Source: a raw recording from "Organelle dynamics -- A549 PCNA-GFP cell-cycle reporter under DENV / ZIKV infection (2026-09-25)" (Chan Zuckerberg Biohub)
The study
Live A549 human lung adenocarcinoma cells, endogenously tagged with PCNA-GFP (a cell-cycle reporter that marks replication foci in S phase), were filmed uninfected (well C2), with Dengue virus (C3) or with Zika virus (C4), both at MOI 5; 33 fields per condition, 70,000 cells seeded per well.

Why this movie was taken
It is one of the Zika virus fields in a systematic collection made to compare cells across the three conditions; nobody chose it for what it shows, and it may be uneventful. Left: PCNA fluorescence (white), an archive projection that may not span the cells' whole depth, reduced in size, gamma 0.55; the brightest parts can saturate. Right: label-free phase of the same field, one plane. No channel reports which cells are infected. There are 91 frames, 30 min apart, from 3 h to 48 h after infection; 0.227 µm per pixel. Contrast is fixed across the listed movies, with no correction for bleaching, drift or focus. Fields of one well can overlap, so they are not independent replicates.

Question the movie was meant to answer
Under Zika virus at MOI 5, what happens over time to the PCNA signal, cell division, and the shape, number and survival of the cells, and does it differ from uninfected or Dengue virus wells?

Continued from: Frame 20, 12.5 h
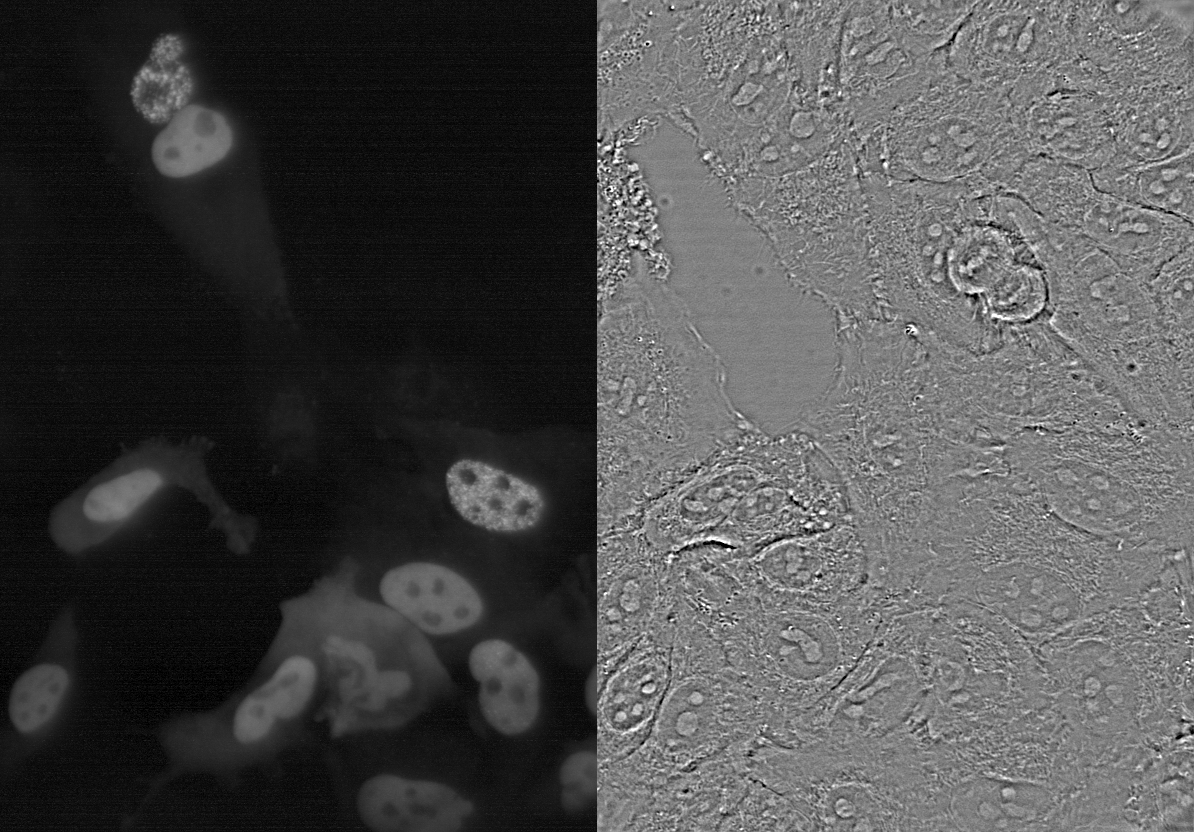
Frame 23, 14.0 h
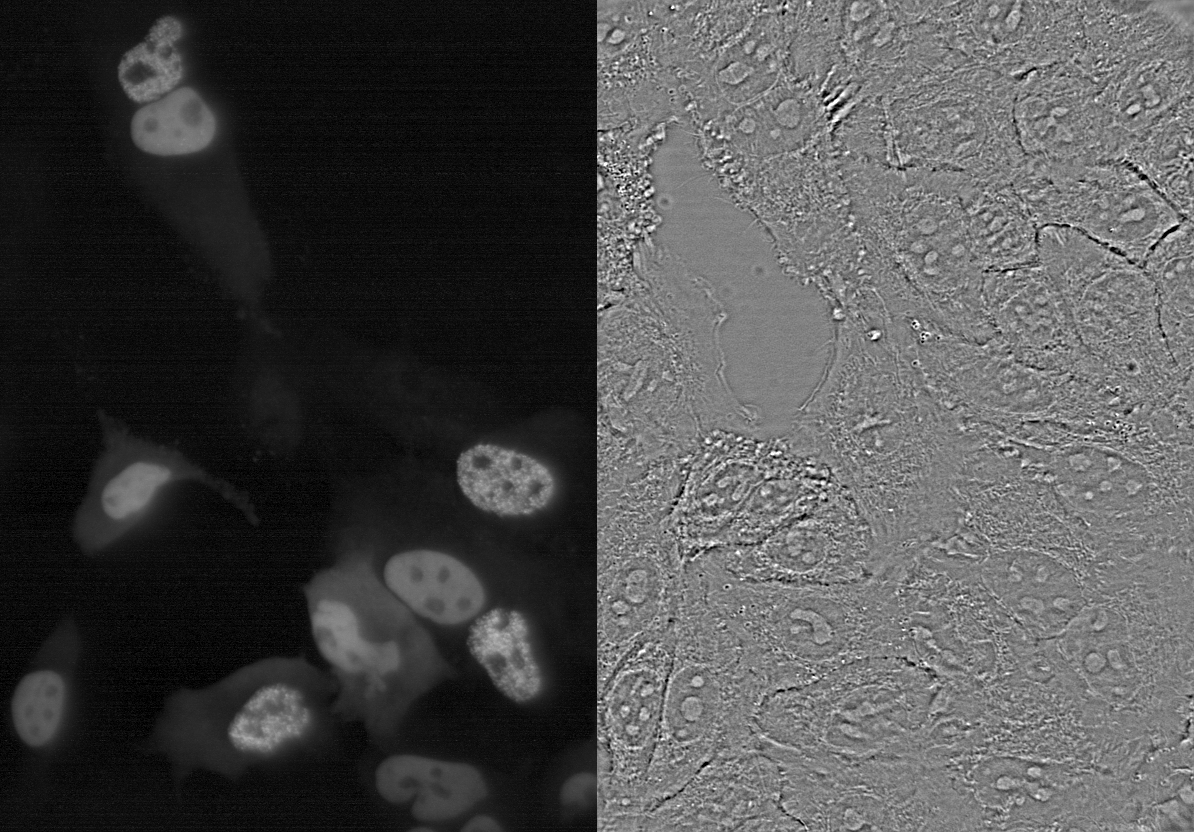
Two more cells have started replicating their DNA. The cleft nucleus at the sheet's lower right, smooth at 12.5 h, was full of PCNA foci by 13.0 h. The daughter nucleus beside the folded one followed by 13.5 h. Both still hold foci at 14.0 h, which favours S-phase entry, although prolonged repair-related loading cannot be excluded. The daughter was born at 9 to 10 h, so its G1 lasted only about 4 h, half that of the cell at the gap's upper margin. It probably inherited enough growth signalling to commit early.

The folded nucleus regained contrast with its cytoplasm by 14.0 h, which weakens the idea of a persistently leaky envelope and fits delayed refilling or partial re-compaction. The first replicating nucleus remains in S after at least 4 h, and the upper-margin nucleus also keeps its foci while its sister stays smooth.

The two-lobed cell finished dividing, with flat, granular daughters by 13.0 h. Cells still enter S and divide, with no visible Zika-related block.

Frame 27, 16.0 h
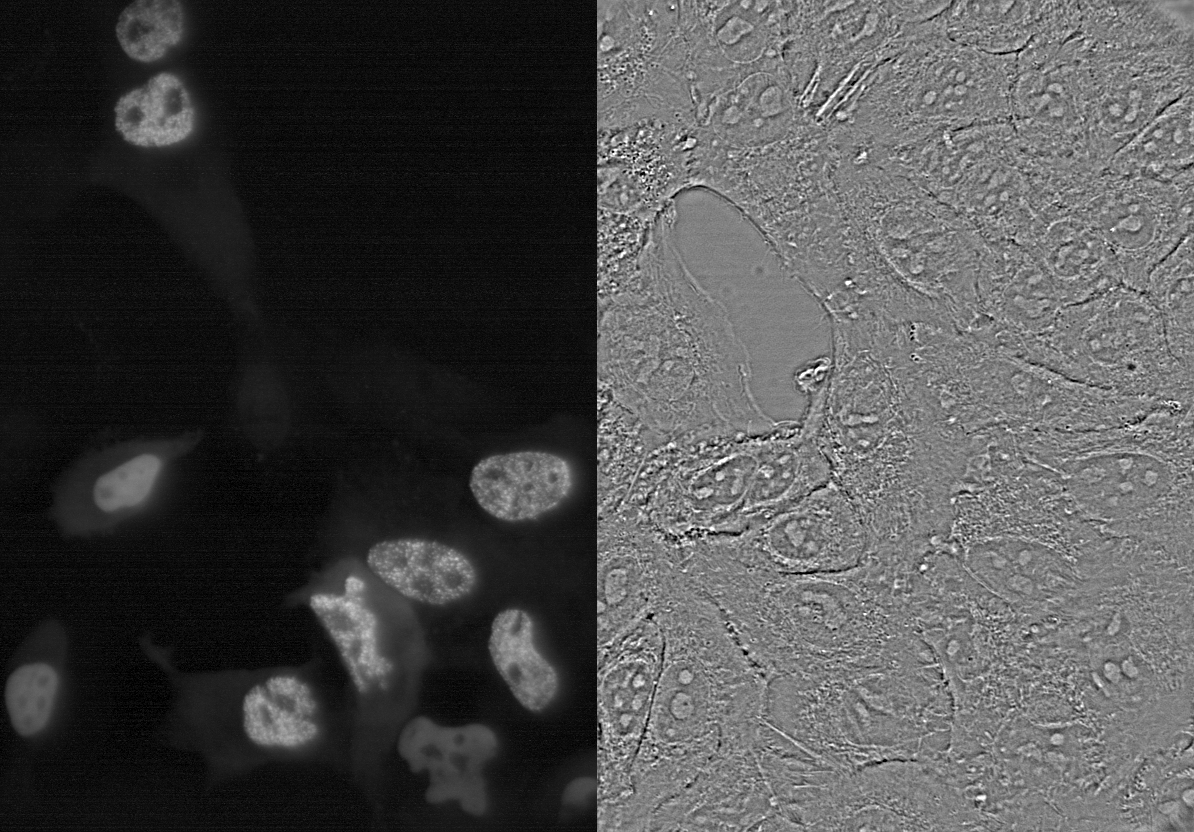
Three more nuclei have begun replicating their DNA, so seven PCNA-positive nuclei now carry foci. The upper-margin sister was smooth at 14.0 h and full of foci by 14.5 h, two hours after its twin. The folded nucleus followed at 15.5 h, also about two hours behind its sibling. In both pairs, then, sisters committed to S at slightly different times, and the folded nucleus's G1 lasted roughly 6 h. Its ability to load clamps argues that its odd shape and weak contrast did not disable it, although it now carries a bud. The oval neighbour showed faint specks at 15.5 h and fine, widespread foci at 16.0 h, the early-S pattern of many small replication sites.

The first replicating nucleus still holds foci after 6 h, and no S exit is seen. Cells lacking detectable PCNA briefly retracted at 14.5 and 15.0 h, probably for division, but daughters are not clear. Staggered G1 exit could explain this cluster of S entries; a viral effect cannot be judged without controls.

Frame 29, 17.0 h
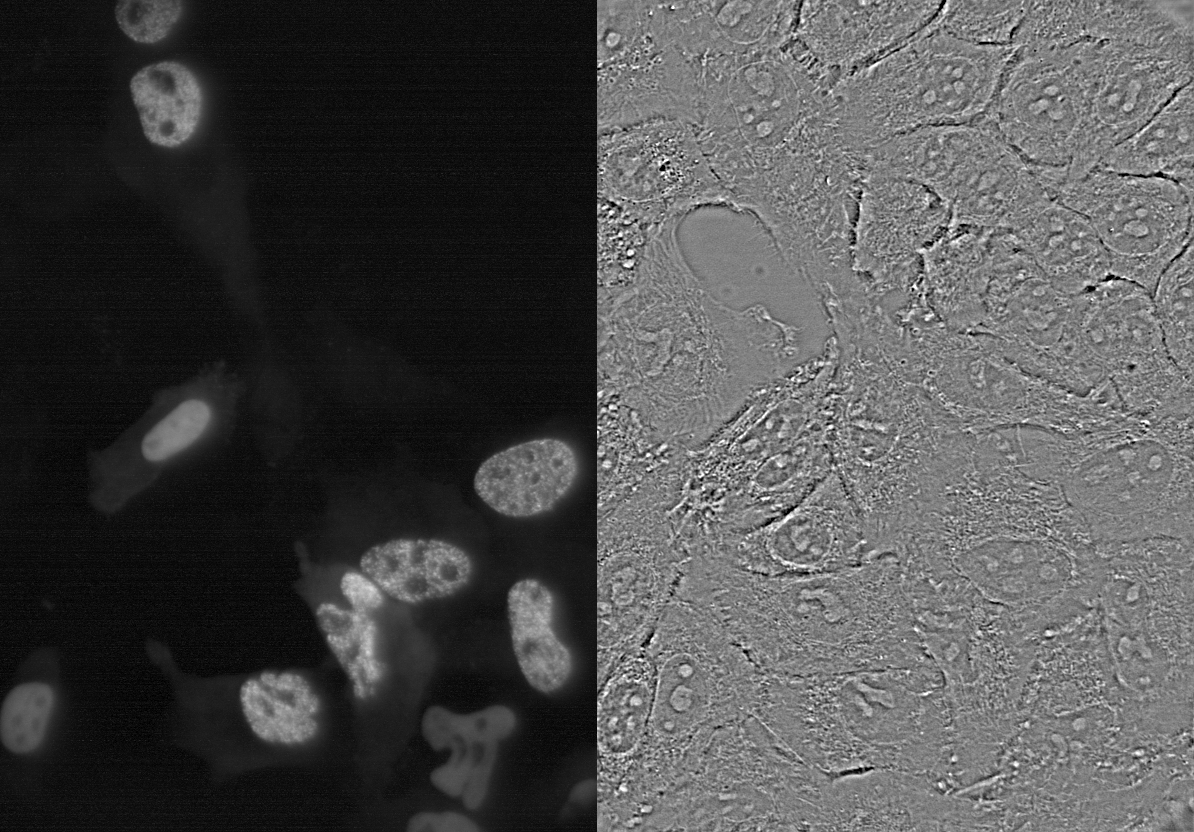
The folded nucleus is pushing more of its contents into its bud while it replicates its DNA. The bud grew from a small knob at 16.0 h to a rounded lobe by 16.5 h, enlarged further by 17.0 h, and stays joined to the narrowing main body at a constriction. Its PCNA is bright and granular, so it probably contains replicating chromatin. Actomyosin squeezing the nucleus through a weak spot in the lamina could drive this, but neither is labelled. Its cytoplasm has not brightened abruptly, so there is no sign of a large envelope rupture.

The dim, smooth nucleus nearby has also become more deeply folded, so distortion is not confined to nuclei in S phase. All seven replicating nuclei still hold foci; the first has done so for 7 h.

The smooth-PCNA cell below the gap, probably a daughter of the lobed cell, elongated and crawled toward the gap, still without foci. The vesicle-rich cells at the gap's far edge have flattened, showing a nucleus with nucleoli among the vesicles by 16.5 h, so at least one is alive and spread. Neighbouring cells advanced into the gap, which narrowed. No new division or death is clear.

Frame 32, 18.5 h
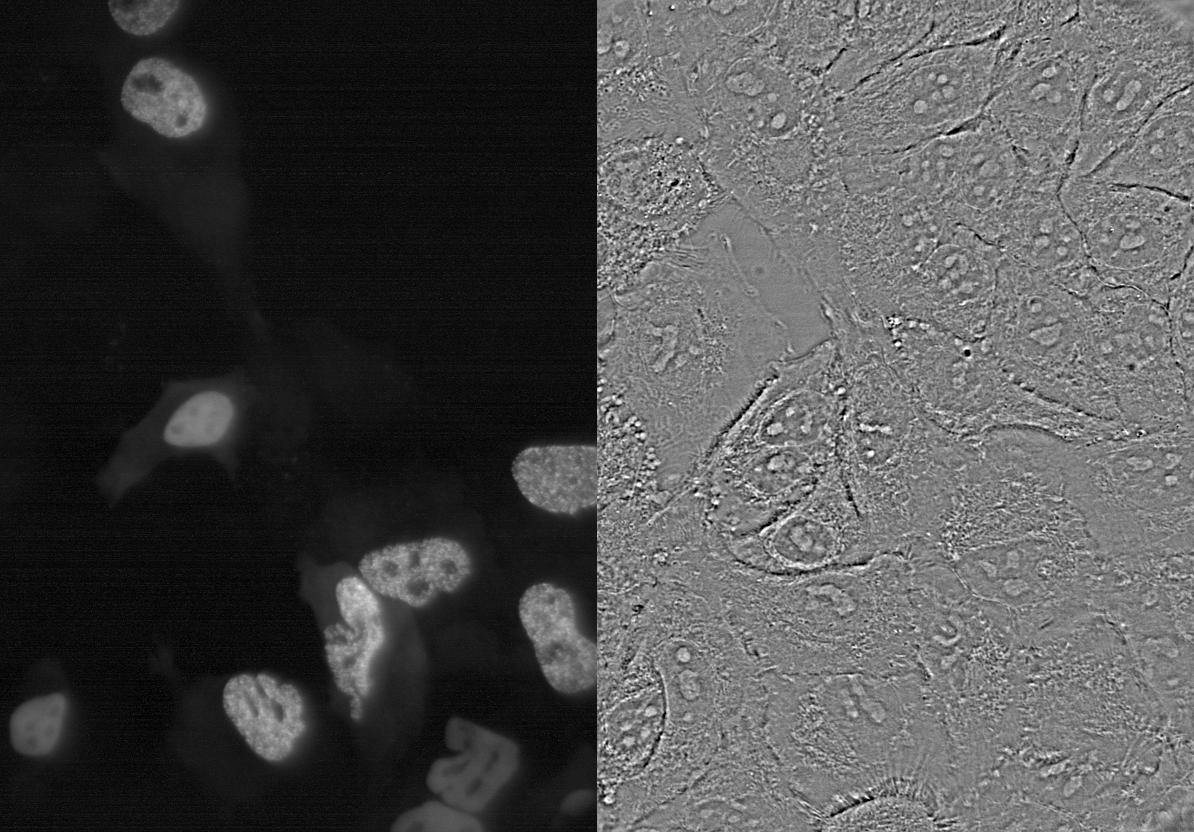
The seven replicating nuclei are all still in S phase; the first has held foci for about 8.5 h. That is within the usual S-phase range of many human lines and well short of the 12 to 15 h that uninfected cells of this line take in the control well, so it does not point to a stall, and none of the seven shows the rim-and-coarse-foci pattern of late S clearly.

The formerly folded nucleus is not pinching off its bud. The constriction widened from 17.5 h, and by 18.5 h bud and main body run together broadly along one side, while a thin PCNA-containing tail extends from the opposite end. Shifting cytoskeletal forces on a soft nucleus probably explain this better than progressive fragmentation. The dim, smooth nucleus also became more compact, so its deformation is partly reversible.

The lobed cell's likely daughter remains smooth about 9.5 h after division, its nucleus now rounder. A neighbouring cell extended a lamella across the gap, nearly closing it. A cell without detectable PCNA rounded on retraction fibres at 18.5 h, probably for mitosis.

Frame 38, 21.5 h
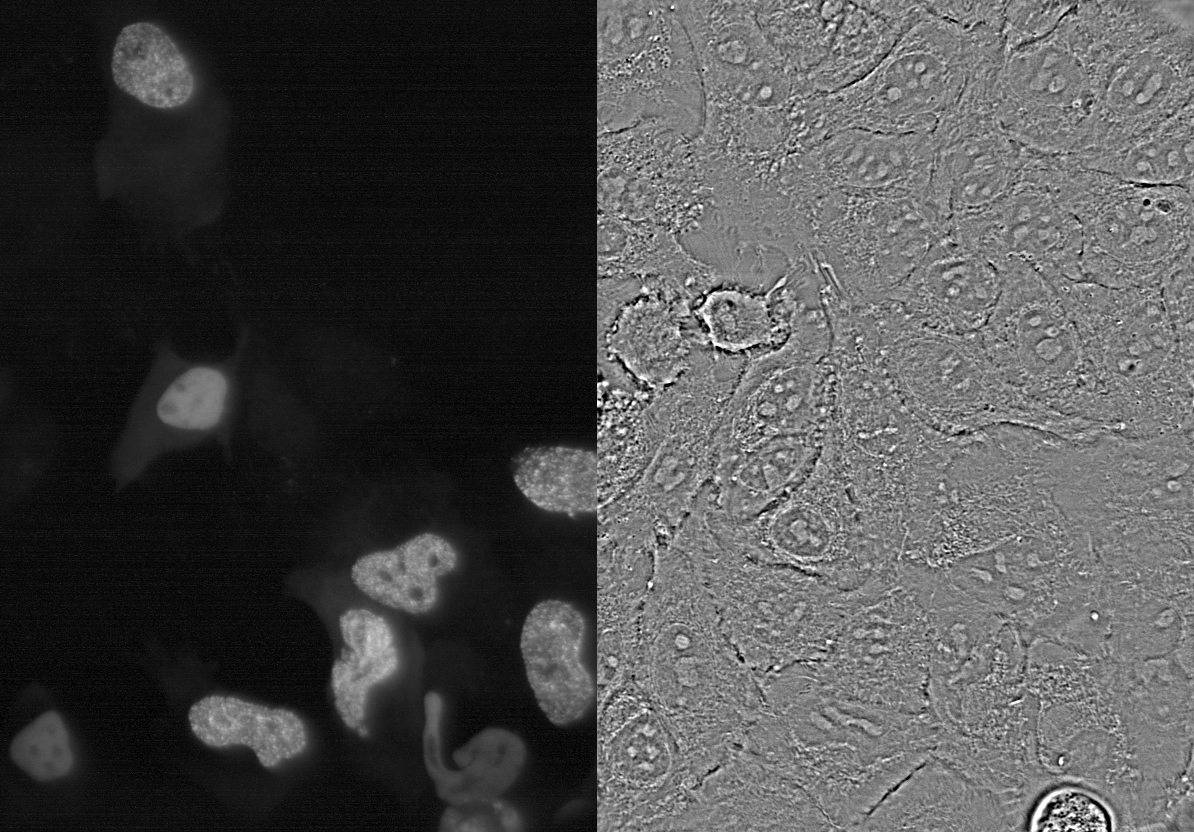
The replicating cells are deep in S phase, and the first tagged cell has died. All six replicating nuclei still in view hold PCNA foci. The first, now at the sheet's right border, has done so for about 11.5 h and its foci have become sharper and brighter, perhaps nearing mid-to-late S. Uninfected cells of this line take about 12 to 15 h over S phase in the control well, so this length is not yet abnormal. The lobed cell's likely daughter stays smooth 12.5 h after division, so it may be in a long G1 or quiescent.

Near the lower margin, a cell whose nucleus held smooth PCNA until 19.5 h blebbed heavily at 20.0 h, its PCNA breaking into bright lumps, and shrank to a refractile sphere by 21.0 h. That fits apoptosis outside S phase. As this began, the adjoining dim nucleus threw out a long, bulb-tipped finger at 20.5 h, which has since thinned but remains attached; local pulling or squeezing is a guess.

Cells without detectable PCNA still divide: one in the sheet rounded on retraction fibres at 20.5 h and had flattened by 21.0 h, probably after mitosis, and one beside the gap rounded at 21.0 h and is probably two granular daughters by 21.5 h.

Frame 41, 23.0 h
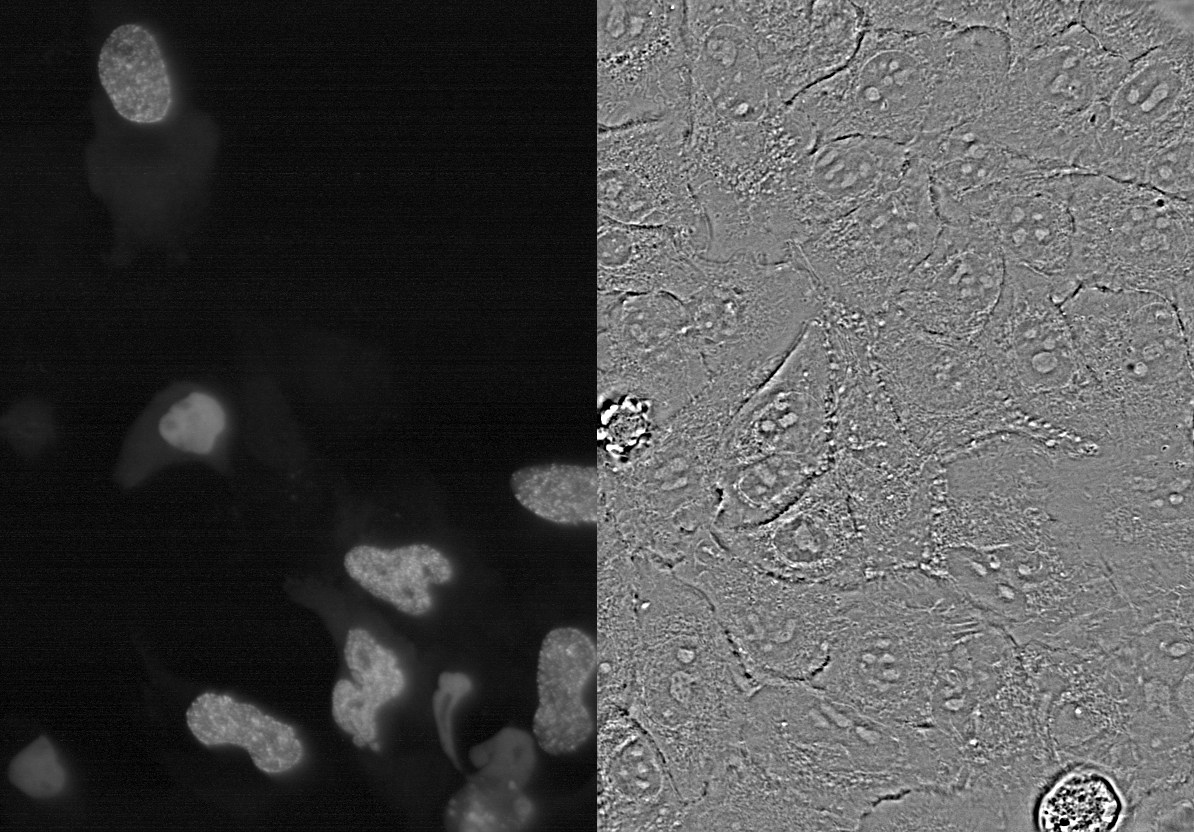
The replicating cells remain in S phase, within the span seen without virus. All six nuclei keep many PCNA foci, and the first has now done so for about 13 h; uninfected cells in the control well hold foci for about 12 to 15 h. The upper nucleus has sharper, brighter foci by 23.0 h, which could mean progress toward mid S, but none shows a few coarse late-S foci or clears to smooth PCNA. The lobed cell's likely daughter is still smooth, 14 h after division.

The dim nucleus's finger narrowed at its base, and by 23.0 h no connection is visible. It has probably pinched off or is held by a thread too thin to detect, leaving a nuclear fragment with PCNA inside.

The two granular cells beside the gap flattened by 22.5 h, supporting completed division. A cell at the left border drew into a clump by 22.0 h and is heavily blebbed by 23.0 h; it is probably dying, though mitosis cannot be excluded. The refractile sphere never respread and keeps its PCNA in bright lumps, which favours death.

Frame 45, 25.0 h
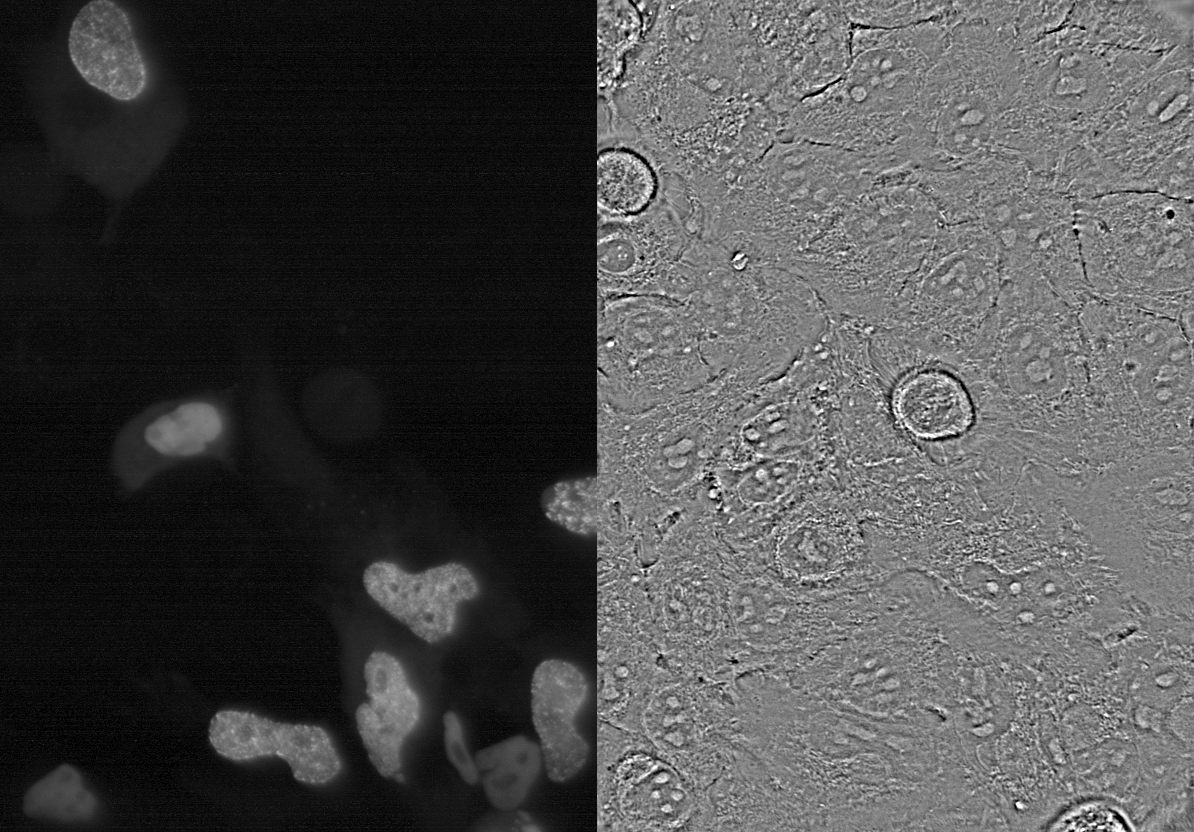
The first cell to enter S phase here is moving into late replication. Its nucleus, at the sheet's right border, has reorganised its PCNA from dense grains into fewer, brighter foci over a darker nucleoplasm about 15 h after foci appeared, which fits progress toward mid-to-late S and argues against complete fork arrest there. The lower-right nucleus and the elongated nucleus near the lower margin have more foci at their rims, possibly late replication of peripheral heterochromatin. The irregular nucleus beside the detached fragment looks smoother but still has edge foci, so S exit is not established.

Division continues. A cell with barely detectable PCNA rounded by 25.0 h, its signal spread evenly through the sphere, as expected after envelope breakdown. A left-border cell has been round since 24.0 h, probably in mitosis. A briefly two-lobed cell at 24.0 h respread by 24.5 h, probably after cytokinesis.

The blebbed left-border cell shrank to a small refractile sphere at 23.5 h, then disappeared, supporting death and detachment. The nuclear fragment remains separate, supporting pinching off.

